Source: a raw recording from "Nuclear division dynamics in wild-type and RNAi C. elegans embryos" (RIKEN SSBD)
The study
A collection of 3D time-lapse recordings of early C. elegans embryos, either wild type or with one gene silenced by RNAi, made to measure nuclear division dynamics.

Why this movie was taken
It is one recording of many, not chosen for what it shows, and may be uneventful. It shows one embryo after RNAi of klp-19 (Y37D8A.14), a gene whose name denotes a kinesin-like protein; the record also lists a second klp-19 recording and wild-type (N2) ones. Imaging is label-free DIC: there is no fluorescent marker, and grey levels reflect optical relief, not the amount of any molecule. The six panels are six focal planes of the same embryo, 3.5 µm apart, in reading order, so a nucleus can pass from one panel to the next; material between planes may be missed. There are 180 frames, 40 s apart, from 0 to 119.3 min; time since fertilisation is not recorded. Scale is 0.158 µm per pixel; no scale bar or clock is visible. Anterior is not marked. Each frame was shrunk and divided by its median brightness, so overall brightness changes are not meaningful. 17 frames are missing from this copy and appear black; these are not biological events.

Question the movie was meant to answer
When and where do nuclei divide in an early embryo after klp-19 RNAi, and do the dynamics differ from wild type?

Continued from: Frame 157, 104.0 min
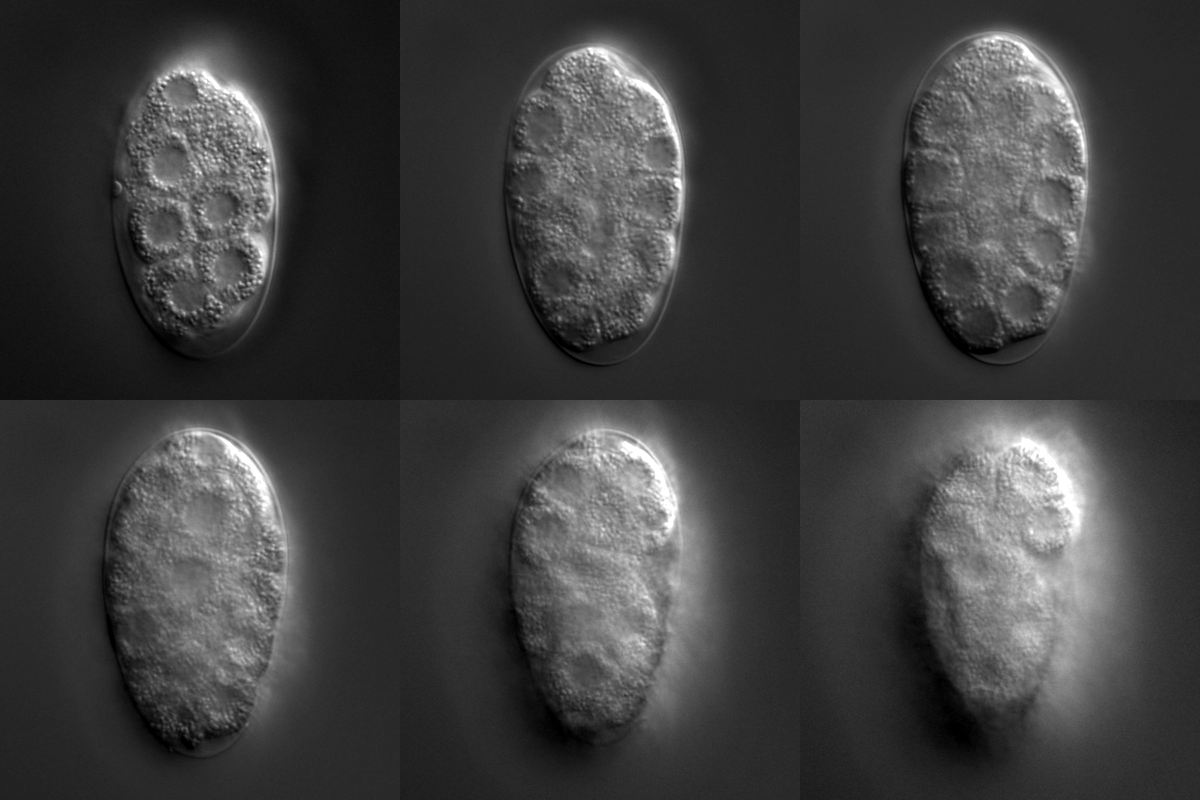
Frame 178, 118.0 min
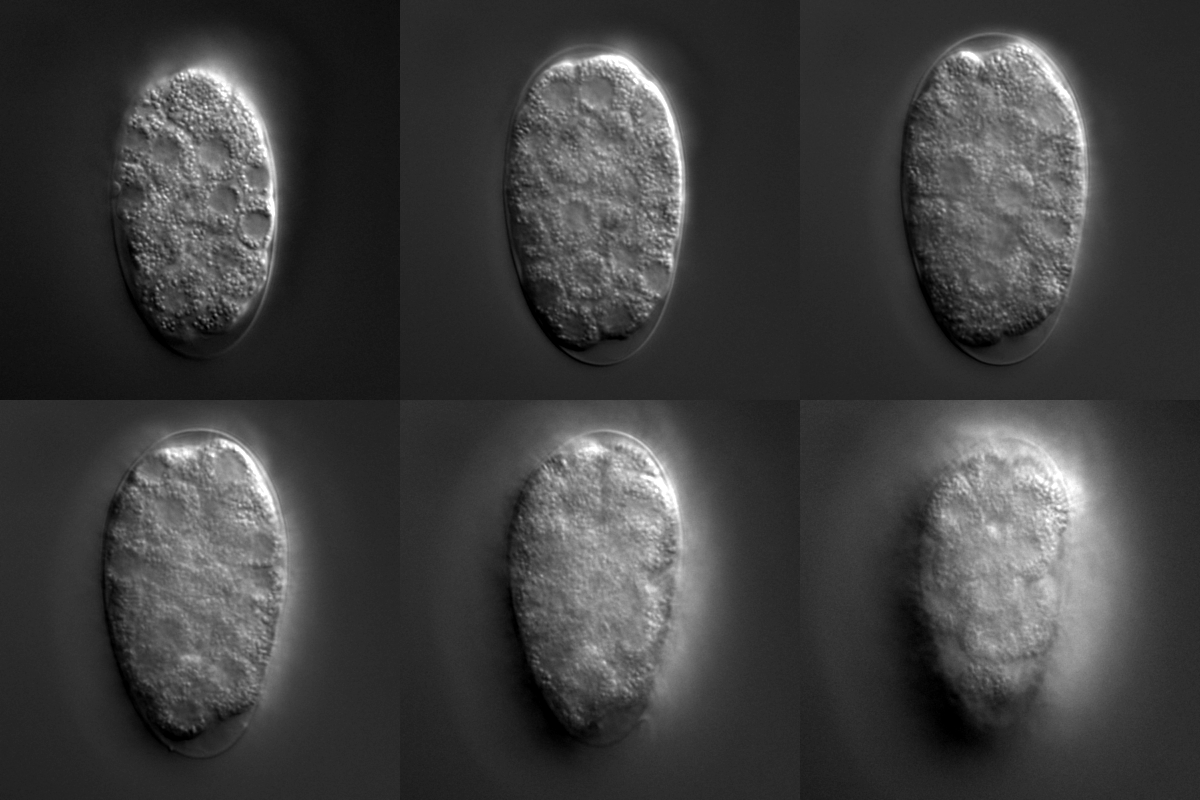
The AB lineage has probably completed another round of division, which in wild type produces 32 AB cells and about 44 in total. Most large AB nuclei in the shallow and middle planes vanish between about 106 and 109 min, consistent with near-synchronous envelope breakdown. The round is slightly staggered: two nuclei at the anterior tip persist to 108.0 min and a third, shallower one near the gapped anterior end to 108.6 min. Smaller round nuclei re-form along the flank from 113.3 min and are more numerous in the shallow planes by 118.0 min. Not every pair of sisters can be traced.

Successive AB nuclear losses, at about 38, 57, 78 and 107 min, show the cycle lengthening, as in wild type.

Centrally, at least one nucleus in a distinctly outlined interior cell stays intact through the AB mitosis and fades only after about 112 min. An interior cell on a slower clock fits an E daughter already inside the embryo, though neither its entry nor its lineage was traced, and fading could mean mitosis or displacement.

Resolved nuclei look single, so klp-19 RNAi has not visibly stopped division; a chromosome marker would be needed to detect subtler defects.

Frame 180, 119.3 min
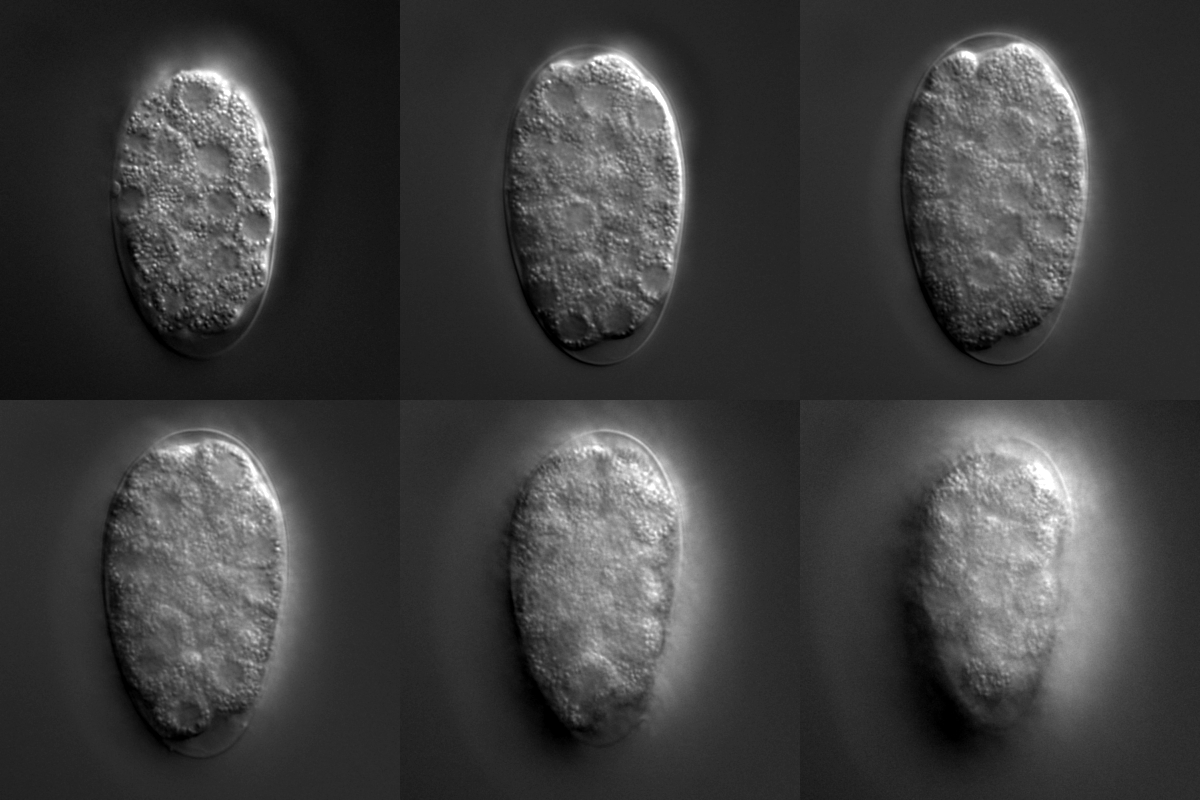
The AB descendants are now mostly in early interphase after their latest division, with nuclei expanding as chromatin decondenses and import resumes. Round nuclei become clearer and more numerous within 80 s: a pair sharpens beside the gapped, presumptive anterior end, and several more appear in the central cells of the third plane. This supports the suspected completion of the AB round.

One nucleus near the opposite, presumptive posterior pole appears in the shallowest plane only at 119.3 min. It probably rose or enlarged into that plane, because 40 s is short for building a nucleus that size.

In the deepest plane, a curved cell boundary fades while transverse boundaries sharpen toward the presumptive posterior. Deep non-AB cells may be dividing or rearranging, but no sister nuclei confirm division.

The recording ends with klp-19 RNAi having caused no gross failure of division or of nuclear reassembly. Incomplete knockdown, redundancy or segregation errors invisible to DIC remain possible, and a timing difference would need comparison with the wild-type recordings.

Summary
The zygote polarised, centred its pronuclei and then divided unequally, setting up lineages with different clocks. The pronuclei met by 0.7 min, their envelopes broke down around 5 min, and the cell cleaved at about 8.7 min into large AB and small P1. AB entered mitosis between 21.3 and 24.0 min, with P1 about two minutes behind; spindle skewing gave a four-cell diamond by 28 min. ABa and ABp entered mitosis at about 37–39 min, EMS at 43–44 min and P2 at about 46–48 min, giving C and a small posterior P3 by 50 min and an eight-cell embryo.

Further AB rounds began near 56–58, 77–79 and 106–109 min, while MS and E (about 64–69 min), C (71–73 min) and C's daughters (95–97 min) divided between them. At each mitosis the yolk-free nuclei vanished, then rounded nuclei re-formed and enlarged. In wild type, PAR polarity, inherited cell-cycle regulators and cell contacts produce this order. By 119.3 min many small AB nuclei were in early interphase.

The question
The movie shows when and where early nuclei divide: AB before P1, ABa and ABp before EMS, EMS before P2, then near-synchronous AB rounds. Intervals between AB nuclear losses were about 15, 19, 21 and 29 min. Two wild-type recordings of the same set gave about 16, 16–19, 19–20 and 27–29 min, with the same AB–P1 lag of about two minutes and the same EMS–P2 order; a third ran faster, with about 14 min between the first two rounds. AB cleaved about 17 min after the zygote here, against 14–16 min in those three, a difference too small to interpret from one embryo. Order, asymmetry and division directions also match, and the resolved nuclei look single and rounded. There is thus no gross klp-19 RNAi defect in this embryo.

In other work, strong klp-19 depletion leaves lagging chromosomes and shortens and slows the zygote's spindle [PMC10634869]. Either knockdown was weak here or the errors lie below what DIC and 40 s sampling resolve. Knockdown was not verified.

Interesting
1. The second klp-19 recording ran about twice as slowly: AB cleaved some 34 min after the zygote, P1 about ten minutes after AB, and the embryo still had four cells at 119 min, yet its visible nuclei were single. The contrast is clear, its cause is not: stronger knockdown, cooler temperature or a damaged embryo could each explain it. More klp-19 and control embryos filmed at one measured temperature, with histone–GFP, would separate these.

2. Clefts and shell gaps opened as cells rounded for mitosis and often filled afterwards, at the anterior end as ABa divided (38–49 min), then above P3 after P2 divided (49–55 min), and again at 95–104 min. This suggests cycles of cortical tension and adhesion, with moderate confidence; rearrangement could contribute. Membrane and myosin markers, with reduced cortical contractility or cadherin, would test it.

3. In the last AB round, three nuclei near the anterior end outlasted most others by about one to two minutes. In one wild-type recording an anterior-tip AB nucleus was likewise among the last to go, so the stagger is probably normal rather than a klp-19 effect. Confidence is low to moderate; lineage tracing with a nuclear marker in several embryos would show whether the lag is reproducible.

After AB's division the re-forming nuclei lay close to the ABa–ABp boundary (28.0 min), but a wild-type embryo at the same stage showed the same spacing, about 9–10 µm between sisters, so this is not evidence of trailing chromatin.

